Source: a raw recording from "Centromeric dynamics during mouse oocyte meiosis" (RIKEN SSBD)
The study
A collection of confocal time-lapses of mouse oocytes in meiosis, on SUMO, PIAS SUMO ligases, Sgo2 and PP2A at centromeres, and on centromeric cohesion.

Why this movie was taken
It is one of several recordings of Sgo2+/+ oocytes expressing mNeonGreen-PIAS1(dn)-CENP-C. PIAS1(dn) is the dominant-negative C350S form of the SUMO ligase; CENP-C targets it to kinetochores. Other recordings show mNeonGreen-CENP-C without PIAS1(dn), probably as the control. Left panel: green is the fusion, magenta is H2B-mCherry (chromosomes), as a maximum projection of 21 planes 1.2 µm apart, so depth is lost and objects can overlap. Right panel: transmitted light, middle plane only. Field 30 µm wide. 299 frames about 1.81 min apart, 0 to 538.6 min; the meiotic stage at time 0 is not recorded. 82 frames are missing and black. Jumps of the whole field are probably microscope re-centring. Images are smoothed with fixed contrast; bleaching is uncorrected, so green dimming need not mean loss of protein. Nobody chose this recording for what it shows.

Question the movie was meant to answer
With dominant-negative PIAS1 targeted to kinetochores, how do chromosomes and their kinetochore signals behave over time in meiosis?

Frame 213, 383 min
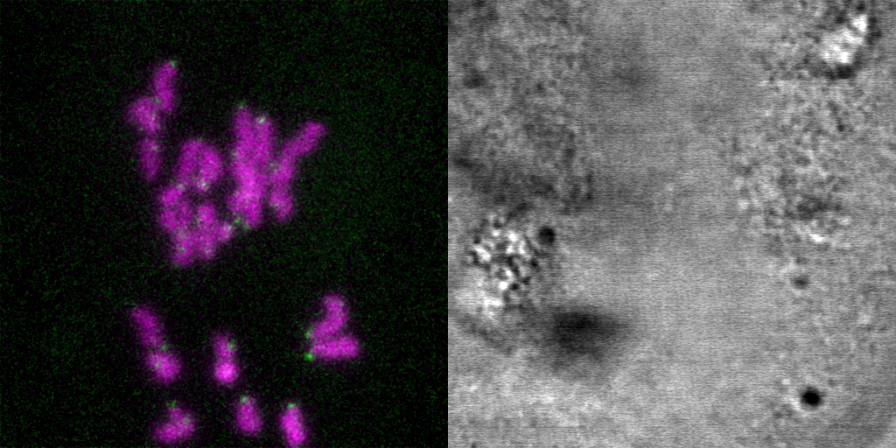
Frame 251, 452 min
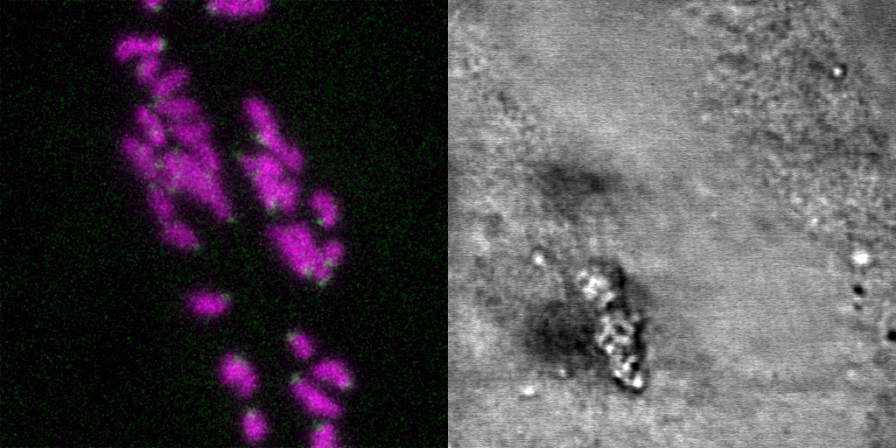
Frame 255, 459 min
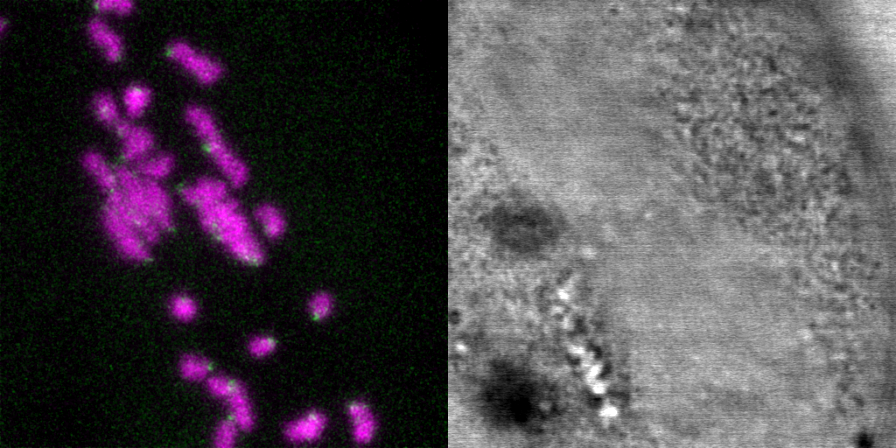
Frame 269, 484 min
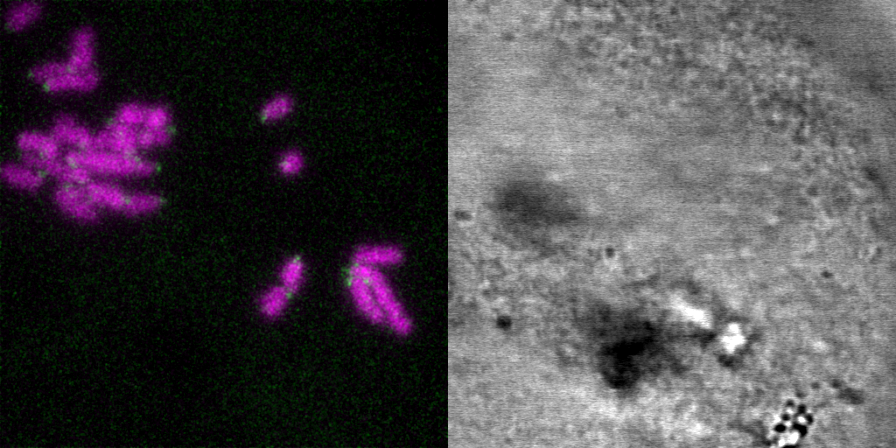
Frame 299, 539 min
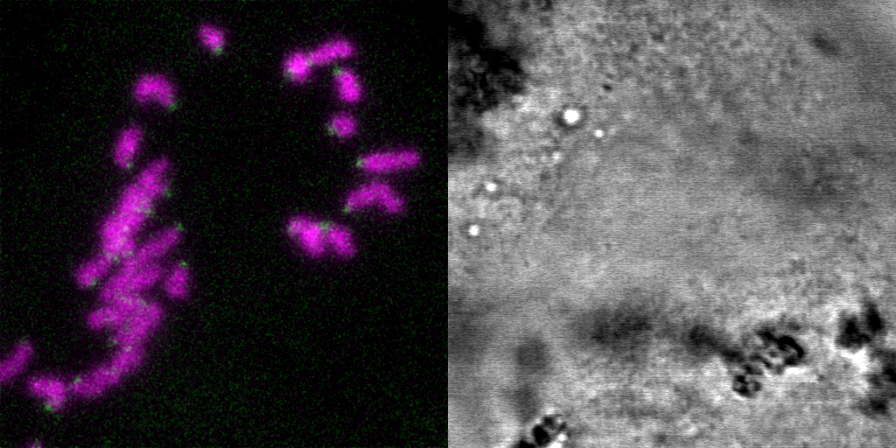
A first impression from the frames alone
Two chromosome populations turn their kinetochores toward one shared empty centre, as if surrounding a single spindle pole. Seen: at 484 min several parallel rods at the cluster edge carry mNeonGreen-PIAS1(dn)-CENP-C on tips facing the outliers. At 539 min a column and an arc of outliers face each other across a chromosome-free space, and many visible spots on both sides point into it. Six outliers are arranged similarly at 336 min. Known: a chromatid without a sister can attach to only one pole stably and cannot balance tension. Inference: chromatids lie on both sides of one pole, including outside the spindle, so the failure is one-pole attachment rather than loss of attachment. Mouse oocyte spindles lack centriolar asters, so a stable population behind a pole is not an obvious expectation.

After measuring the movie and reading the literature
Loose chromatids beyond the spindle face inward
In a mouse egg whose sister chromatids separated too early, loose chromatids far from the main group mostly turn their attachment ends back toward it; in one clear frame, and more often in a second egg, they ring one empty spot that could be an end of the spindle, although no spindle was imaged.

Two tests the claim needs went badly or could not be run. In this movie, chromatids lying between the main plate and the proposed centre turn away from the plate no more than chance (54% of 63 measurements, CI 46-62%), and a local centre predicts kinetochore direction no better than the plate itself (0.27 v 0.32; better in 18 of 45 frames). And no microtubules, poles or depth were recorded, so a spindle pole cannot be shown.

What is seen is this. After the first division, in an oocyte carrying kinetochore-targeted dominant-negative PIAS1, the chromosomes scatter into rods, most with one green spot near an end (279 of 399), as single chromatids should have. Rods beyond the fitted centre turn their spots back toward the plate in 84% of 96 measurements. In frame 296, nine of ten isolated rods point to one empty place and surround it. The first reader's picture at 484 and 539 min is recognisable, but in frames 269-299 only five frames can be measured; frames 187, 290 and 299 change significance with segmentation and 292 is not significant.

One replicate of five movies opened, L3, shows the pattern better. Rosettes with kinetochores inward lie beside the plate; 71 of 105 testable frames pass the rotation test; between-zone chromatids turn away from the plate in 66% of 236 measurements, CI 59-71%; and the local centre beats the plate in 46 of 77 paired frames. L8 is inconclusive. L7 and both CENP-C controls opened show no anaphase, so nothing can be said about normal meiosis II.

The likeliest reading is that unpaired chromatids are held by one pole at a time. The roughly 12 µm offset and granule-poor cytoplasm fit, but these are indirect. Projection matters: flattening 21 planes can turn a belt into a ring, and a control oocyte in early meiosis I shows an inward-facing ring scoring 0.63. There the centre is near the main mass; in L3 and the main movie it is about 12 µm away. Projection could still shorten vectors and put chromatids from different depths around one apparent centre. Smoothing should not create convergence; the 82 black frames and exclusion of clumps reduce and may bias the sample.

Early loss of cohesion is probably what the source was about. Single chromatids moving between or collecting at poles of mouse oocytes are known (PMC3898714; univalents, PMC8629431). What remains is the rosette, in one oocyte and a few frames of another, awaiting a pole marker.

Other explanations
1. Outlying kinetochores just face the plate or spindle, with no local centre. In the main movie this fits as well (0.32 v 0.27) and cannot be excluded; frame 296 is the exception. In L3 it is disfavoured (0.25 v 0.38 for the centre; between-zone 66%). About 20%.
2. A belt or shell of chromosomes seen in projection. Control 160917_L7 in early meiosis I shows a ring of bivalents facing inward, leave-one-out 0.63 in 8 frames, so convergence alone does not identify a pole. Against: that centre is about 5 µm from the main mass, not about 12 µm, and there plate direction wins (0.74 v 0.63). About 10%.
3. An extra microtubule focus or second spindle. Needs a pole marker. About 8%.
4. Chance: rejected for convergence in L3 and main frames 180-254; not securely rejected for the last 30 frames alone, nor for the two-sided part in the main movie. About 2%.

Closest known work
Nearest: PMC3898714 (opened, passages). Rec8 cleavage in mouse oocytes gives single chromatids that move from one end of the spindle to the other, and in Mlh1-/- oocytes go to one pole or another without congression. Same: single chromatids, one-pole behaviour. Different: meiosis I; no ring or kinetochore direction in the passages read.
PMC8629431 (opened, passages): univalents move back and forth between poles, with CENP-C and H2B markers; no ring described in the passages.
PMC5612927 (opened, passages): without Sgo2, single sisters cannot form tension-bearing attachments in metaphase II.
PMC9101661 (opened, passages): review; chromosomes behind spindle poles and monotelic attachment there, mainly cells with centrosomes.
PMC12436617 (opened, passages): single chromatids in MII oocytes; cites Ding et al. 2018.
Left as possibly new: kinetochore-inward rosettes of single chromatids beside the plate in one oocyte (L3), plus one clear frame in the main movie.

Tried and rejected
Watershed splitting mis-split the plate and moved the centre. In-sample fitting inflates cosine (null about 0.3), so leave-one-out with nulls was used. My earlier 'near-side' class in a check wrongly mixed in chromatids behind the plate; a check separates the zones and runs centre against plate on the same frames, which weakened the main-movie claim. Control lines of a check were cut off and not used; checks replace them. Not possible here: 3D vectors, pole or tubulin imaging, a normal meiosis II control, tracking of single chromatids.

